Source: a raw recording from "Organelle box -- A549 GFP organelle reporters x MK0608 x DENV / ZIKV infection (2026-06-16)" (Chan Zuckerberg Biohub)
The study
Live A549 human lung adenocarcinoma cells, each well carrying one GFP organelle marker and one mCherry virus reporter, are imaged with or without dengue or Zika virus, in MK-0608 (an inhibitor of viral genome replication) or its solvent DMSO.

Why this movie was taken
It is one of 8 fields of well B5, uninfected, with 30 uM MK-0608: a drug-without-virus control for the Zika wells. Fields may overlap and are not independent replicates. Top left: GFP-TOMM20 (mitochondrial outer membrane), maximum projection that may miss part of the cells' depth. Top right: label-free phase, one plane. Bottom left: mCherry pAL17, a ZIKV translocation sensor; from general knowledge, such sensors are anchored in the endoplasmic reticulum and move into the nucleus when cut by viral protease. Bottom right: merge, GFP green, mCherry magenta. Spinning-disk confocal, 0.353 µm per pixel; 4 frames at 0, 6, 12 and 18 h after the first, so events between frames are unseen. Contrast is fixed, gamma 0.7; bright parts can saturate; bleaching, drift and focus are uncorrected.

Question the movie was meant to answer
Without virus but with the drug, how do the mitochondria, the sensor's distribution and the cells look over 18 h, and does anything change?

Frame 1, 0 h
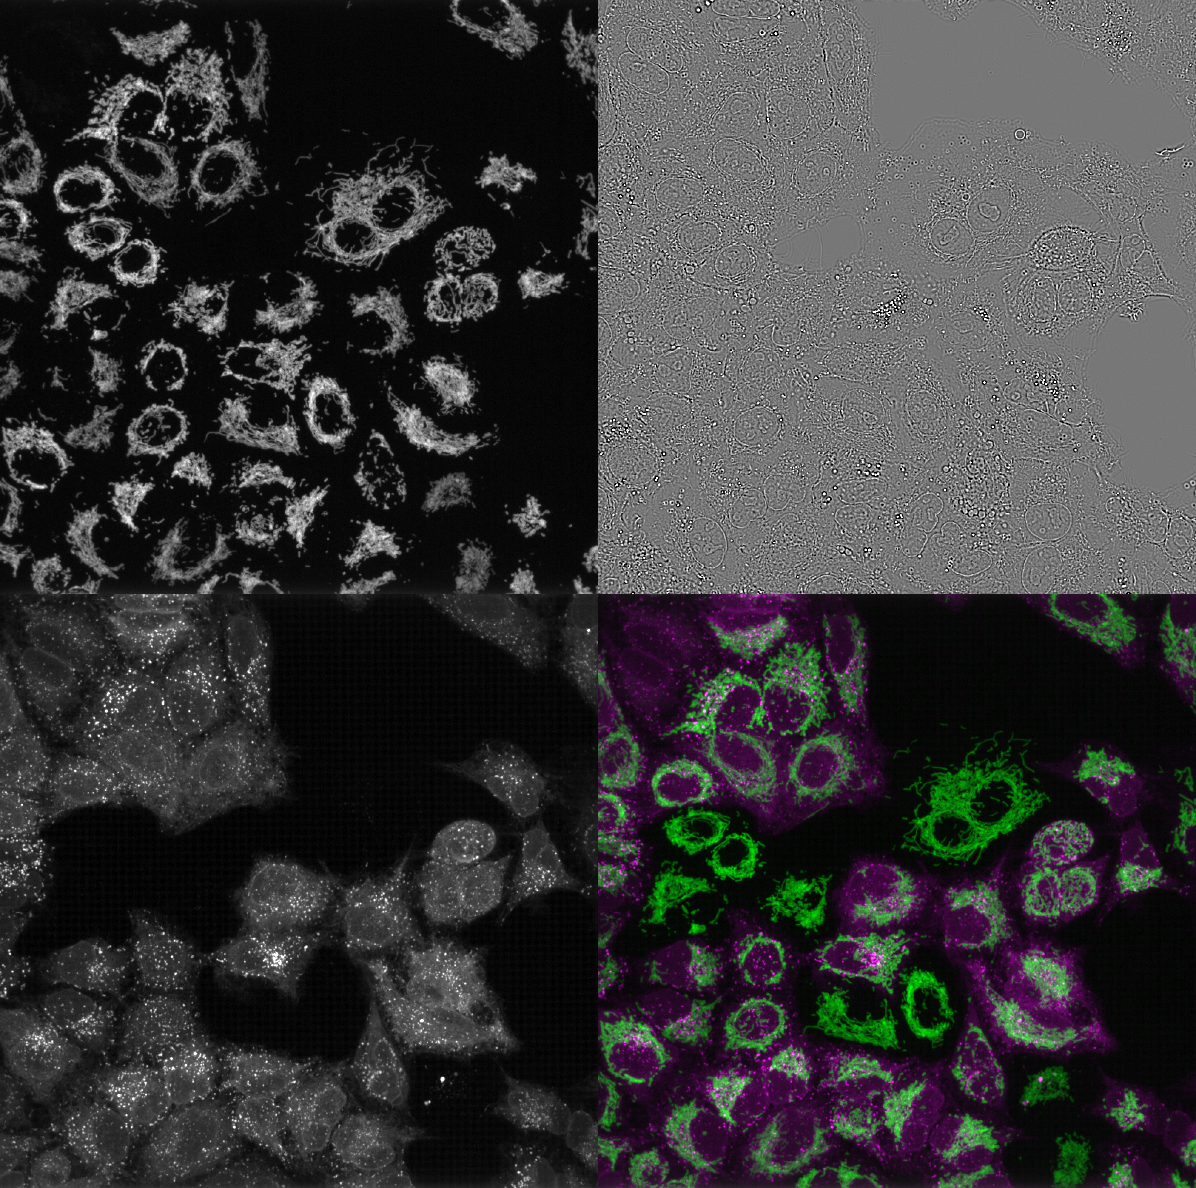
These A549 lung carcinoma cells form a patchy epithelial sheet with cell-free gaps. Their mitochondria normally fuse, divide and travel along microtubules, and TOMM20 outlines the outer membrane. In infected cells the viral protease should cut the pAL17 sensor, releasing mCherry to the nucleus; without virus the sensor should stay outside it. MK-0608 is a nucleoside analogue aimed at the viral polymerase. Related 2'-C-methyl nucleotides also inhibit human mitochondrial RNA polymerase in vitro [PMC3499576], so this control asks whether the drug alone disturbs the mitochondria or the sensor.

At this first time point the mitochondria look like working networks: threads and short tubules encircle the nuclei or gather on one side. A large, spread cell with two nuclei in one continuous cytoplasm, most simply binucleate, sends its longest tubules mainly toward the upper gap, while a few cells have sparser, shorter pieces. On the right, one cell has rounded up, with mitochondria folded over it, no clear nuclear outline and thin fibres still holding it to its surroundings; it may be preparing to divide. Beside it lies a compact pair.

The sensor spreads through the cytoplasm, rims many nuclei as an ER-anchored protein would, and forms bright puncta, perhaps lysosomes or aggregates, with no widespread nuclear accumulation. Expression is mosaic for both reporters. Some cells with bright TOMM20, including the large spread one, show almost no sensor and cannot report cleavage, while a small group at the sheet's upper left carries sensor with almost no TOMM20. Drug exposure before this frame is not stated, so this is not necessarily an untreated baseline.

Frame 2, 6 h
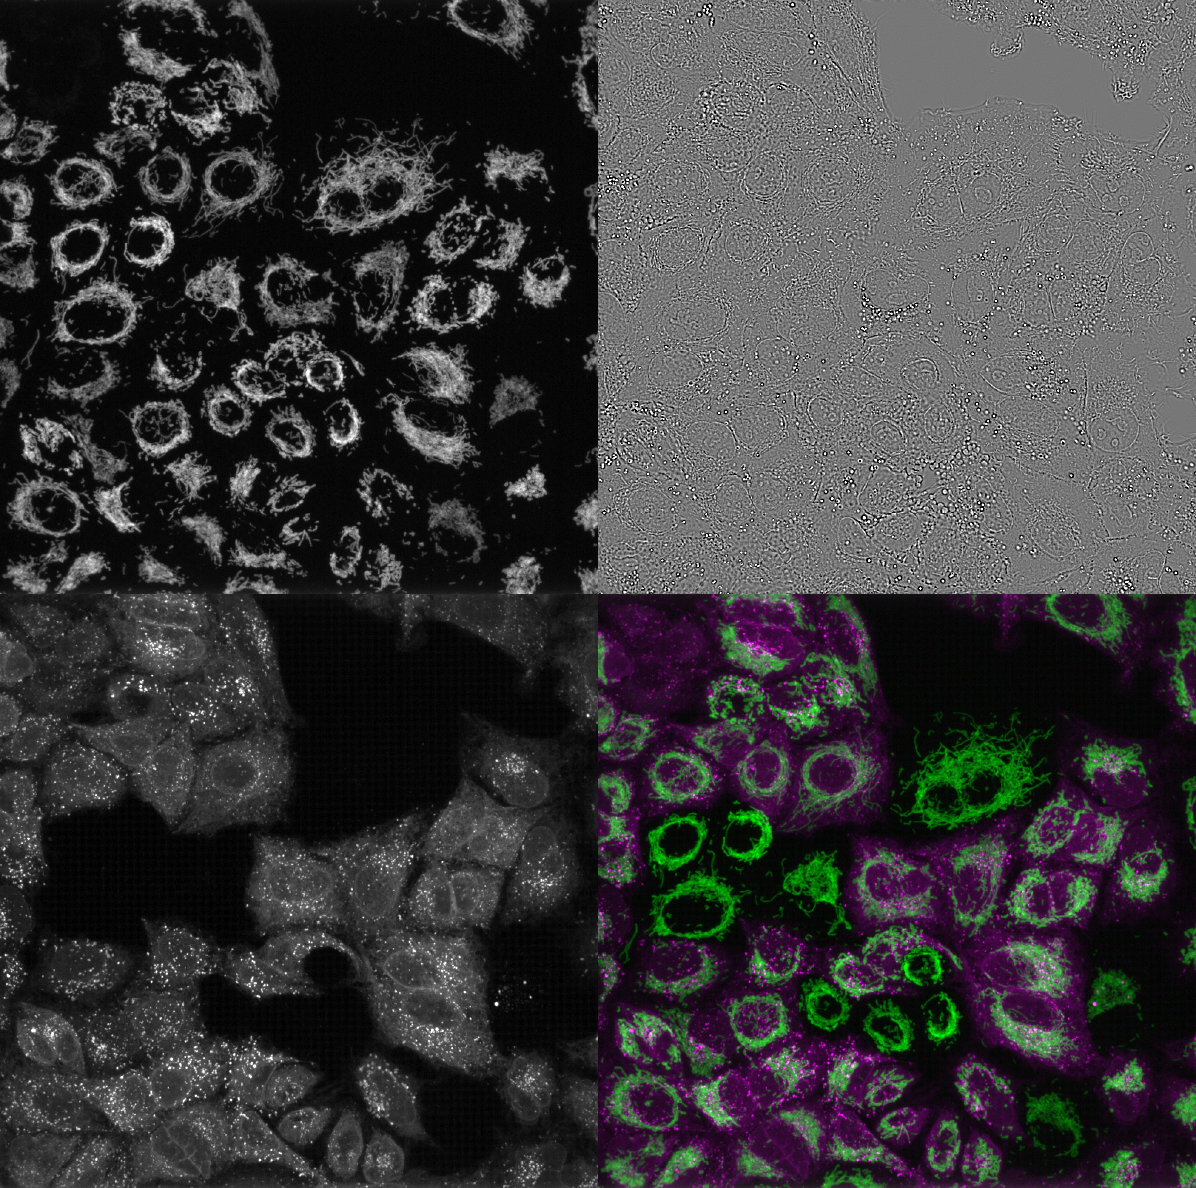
The cells remain motile and are dividing under the drug. Near the upper left one cell has rounded up, with short mitochondria around an elongated, sensor-free patch and no clear nuclear outline, the look of condensed chromosomes in mitosis. The rounded cell on the right has been replaced by two flat neighbours, so it probably divided; with the adjacent pair they make four angular cells, several with mitochondria now beside their nuclei. Two neighbouring sensor-negative cells in the middle of the sheet have been replaced by four smaller ones with compact mitochondrial rings, most simply two divisions between frames, although migration is possible. In phase, spreading cells have filled the small central gap, almost closed the right-hand one and narrowed the upper one, so open substrate falls from about 11% of the field to under 5%.

The mitochondria remain tubular. The large binucleate cell has moved its nuclei roughly 8 µm toward the upper gap and carries its tubules with it, still weighted toward that open side, which suggests a polarized, advancing cell. There is no general fragmentation or swelling. This argues against gross structural damage, but TOMM20 cannot show whether respiration or mitochondrial transcription is normal.

The sensor stays cytoplasmic and punctate, with many nuclei visibly darker than their surroundings and outlined by a rim, as expected without viral protease.

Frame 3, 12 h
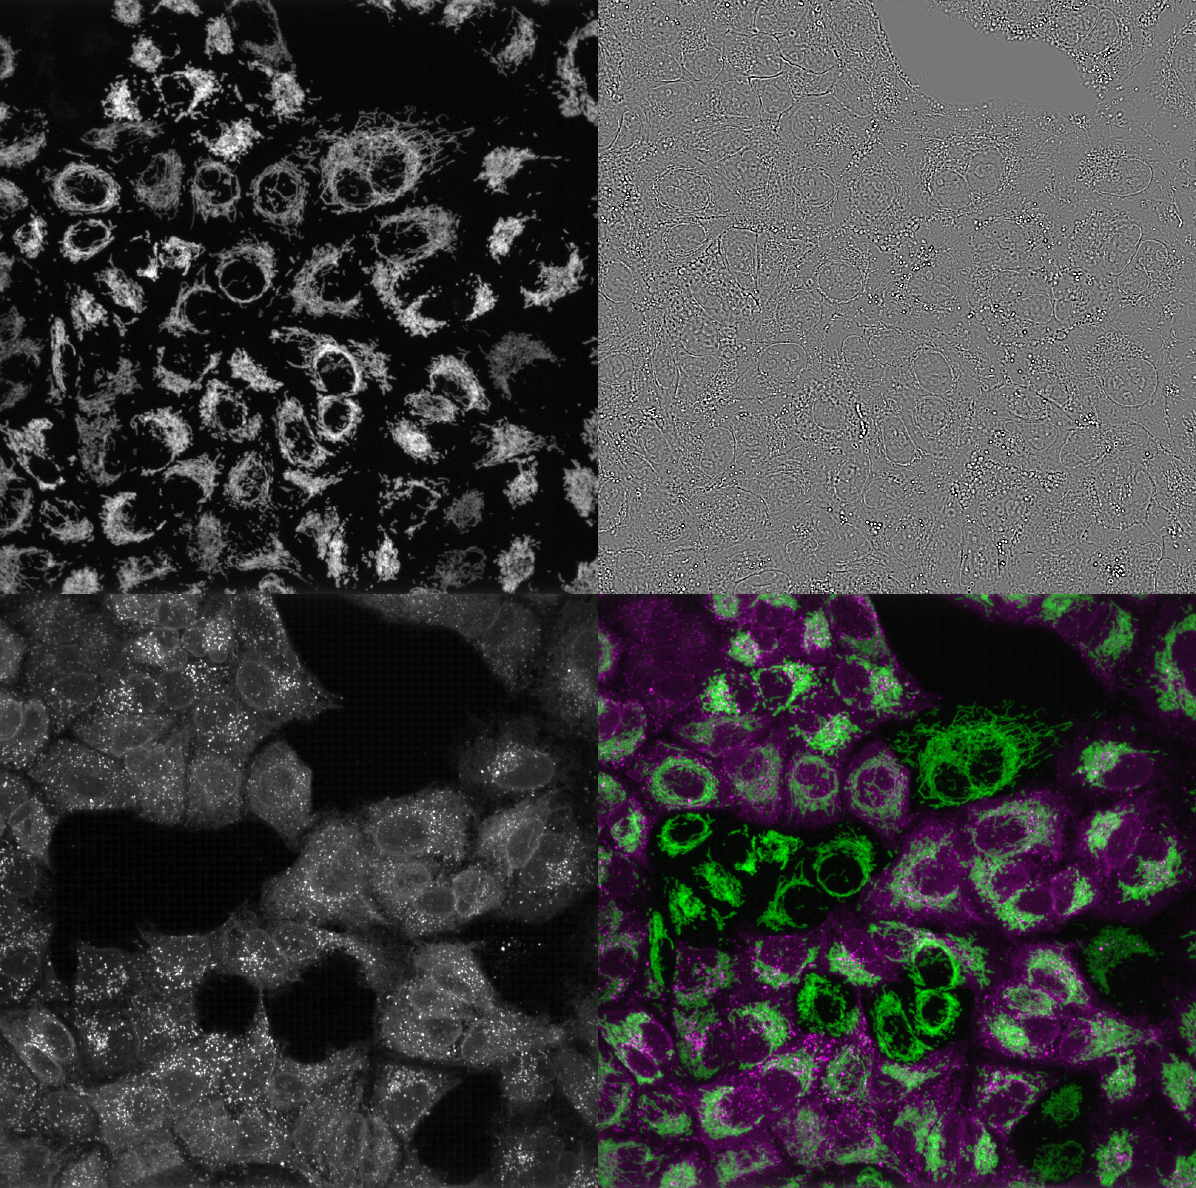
The cells keep proliferating and spreading, so 30 uM MK-0608 is not stopping growth over this interval. The left sensor-negative patch doubles from about four cells to about eight, with smaller mitochondrial clusters, as if each cell divided once; one of the eight is a thin cell at the patch's lower edge. One dim negative cell near the lower right is replaced by two. The rounded cell at the upper left is gone, and flattened cells with ordinary nuclear outlines occupy its place, consistent with a completed division. Inherited lack of sensor is the simplest reason that the negative groups stay negative. The central four negative cells remain four but have enlarged, and sensor-positive cytoplasm now separates one from the rest. In phase, the sheet's edges have advanced into the upper gap, the only sizeable one left, at about 3% of the field.

As the sheet crowds, more cells hold mitochondria in dense caps beside the nucleus. The large binucleate cell still faces the open gap: its mitochondria now centre about 7 µm ahead of its nuclei, against about 4 µm at 0 h, so its polarization has strengthened rather than begun here. Tubules still dominate, but some clusters look stubbier and more granular; crowding, focus or a mild drug effect could explain this, and this well alone cannot separate them.

The sensor remains cytoplasmic and punctate, with no general shift into nuclei.

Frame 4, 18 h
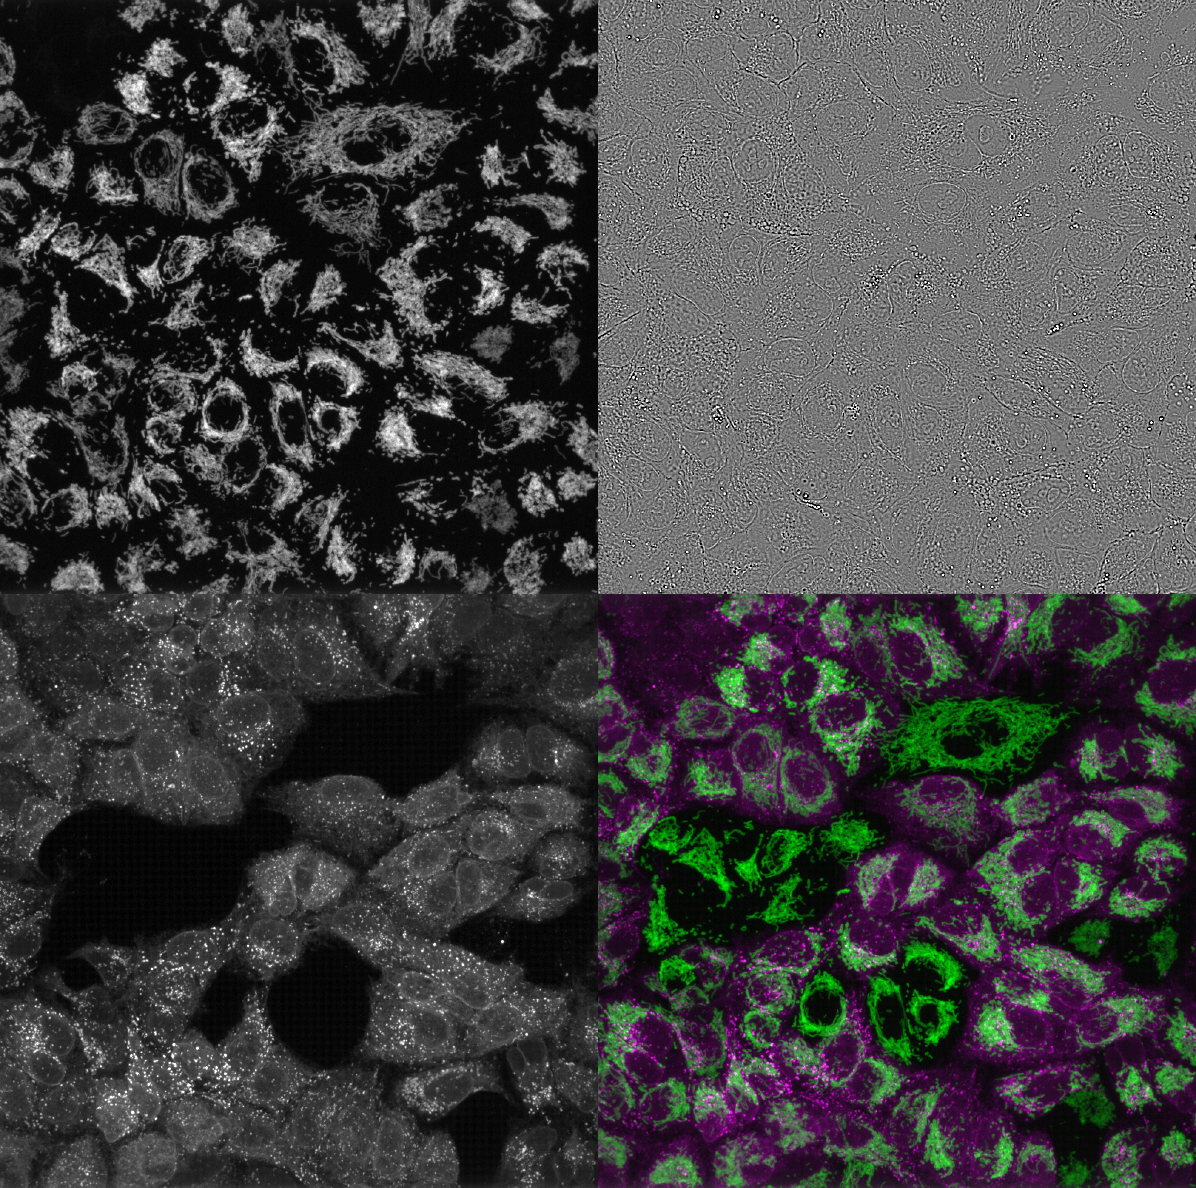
The sheet has reached confluence and stays viable in the drug: cells have spread thin cytoplasm across the last of the upper gap, leaving no sizeable bare patch in phase, and the newcomers there, with room to flatten, hold long, separate mitochondrial tubules. A dim, sensor-negative cell at the right has been replaced by two, most simply by division. The central four negative cells remain four, and the left patch is still about eight, with one of its cells now enclosed by sensor-positive neighbours, so division is not uniform.

The large cell still has two nuclei, which phase shows pressed together; its mitochondria now surround them as one merged opening and reach both ends of an elongated body. Its tubules were weighted toward the gap while the gap was open. Now that the gap has closed, the mitochondria centre within about 2 µm of the nuclei. Loss of the free edge probably removed the cue for a front, so the cell and its mitochondria stretched along one axis instead.

The stubbier clusters have not progressed to general fragmentation, favouring crowding or focus over cumulative drug injury. The sensor remains cytoplasmic and punctate, with nuclei mostly no brighter than the cytoplasm around them. Structure therefore looks tolerant of MK-0608 over 18 h, but respiration is unmeasured and excluding subtle effects needs the DMSO wells.

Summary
A549 cells grow as a motile epithelial sheet, with mitochondria held around their nuclei by fusion, fission and probably microtubule transport. The pAL17 sensor should leave the cytoplasm only when cut by viral protease, which is absent here.

At 0 h the sheet had open gaps over about 11% of the field, tubular mitochondria and mosaic expression of both reporters. By 6 h cells had nearly closed the right-hand gap, two central sensor-negative cells had become four, a rounded cell on the right had been replaced by two, and another cell looked mitotic. By 12 h the left negative patch had grown from about four cells to about eight, and perinuclear mitochondrial caps were commoner. By 18 h cells had closed the upper gap, and those spread there held long tubules. A large binucleate cell weighted its mitochondria toward that gap while it was open and lost the bias once it closed. Growth and migration therefore continued under MK-0608. Mitochondria stayed mainly tubular while their arrangement changed with spreading and crowding. The sensor stayed mostly cytoplasmic and punctate, with rims around nuclei.

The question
Partly answered. Without virus, the drug-treated cells keep spreading and increasing in number. All four frames show mainly tubular mitochondria, with no general fragmentation or swelling. The main mitochondrial change is more perinuclear clustering, some of it stubbier, at 12 and 18 h. Crowding is the likeliest cause, and an uninfected DMSO field from the same experiment shows similar caps and stubby clusters without the drug. The sensor shows no general nuclear entry: sampled nuclei carry about 0.75 to 0.8 of the signal around them at 6 and 18 h, and some of that may come from cytoplasm above or below. In a Zika-infected DMSO field, by contrast, many nuclei are several times brighter than their cytoplasm by 18 h, so the sensor can respond.

The movie shows no gross toxicity or widespread false sensor activation. It cannot establish that the drug has no effect: respiration is unmeasured, earlier exposure is unknown, and a quantified comparison with DMSO across replicate wells is needed.

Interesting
1. Sensor-negative cells persist as groups while increasing in number; a minor group also has dim TOMM20, and another group carries sensor with almost no TOMM20. This suggests inherited loss or silencing of each reporter independently. Persistence is clear, inheritance only probable. Frequent imaging with lineage tracking, then sorting cells and measuring reporter DNA and mRNA, would test it.

2. A dim, sensor-negative cell near the lower right at 0 h carries a few bright mCherry spots. A similar cell with such spots lies farther up at 6 and 12 h, and at 18 h spots remain at the two cells that replace it. It may be one migrating cell that engulfed a neighbour's material and shared it at division, or one with residual sensor in lysosomes; attached debris is also possible. Confidence is low. Lysosome staining, z-stacks and co-culture with unlabelled cells would distinguish these.

3. Long, separate tubules occur in widely spread cells, whereas crowded cells often hold compact caps, and the large binucleate cell's mitochondria followed its free edge. Available area and open edges may set mitochondrial layout through the microtubules. Confidence is moderate, because cell height also affects the projection and the edge effect rests on one cell. Micropatterned cells of fixed area, with and without nocodazole and MK-0608, would test it.

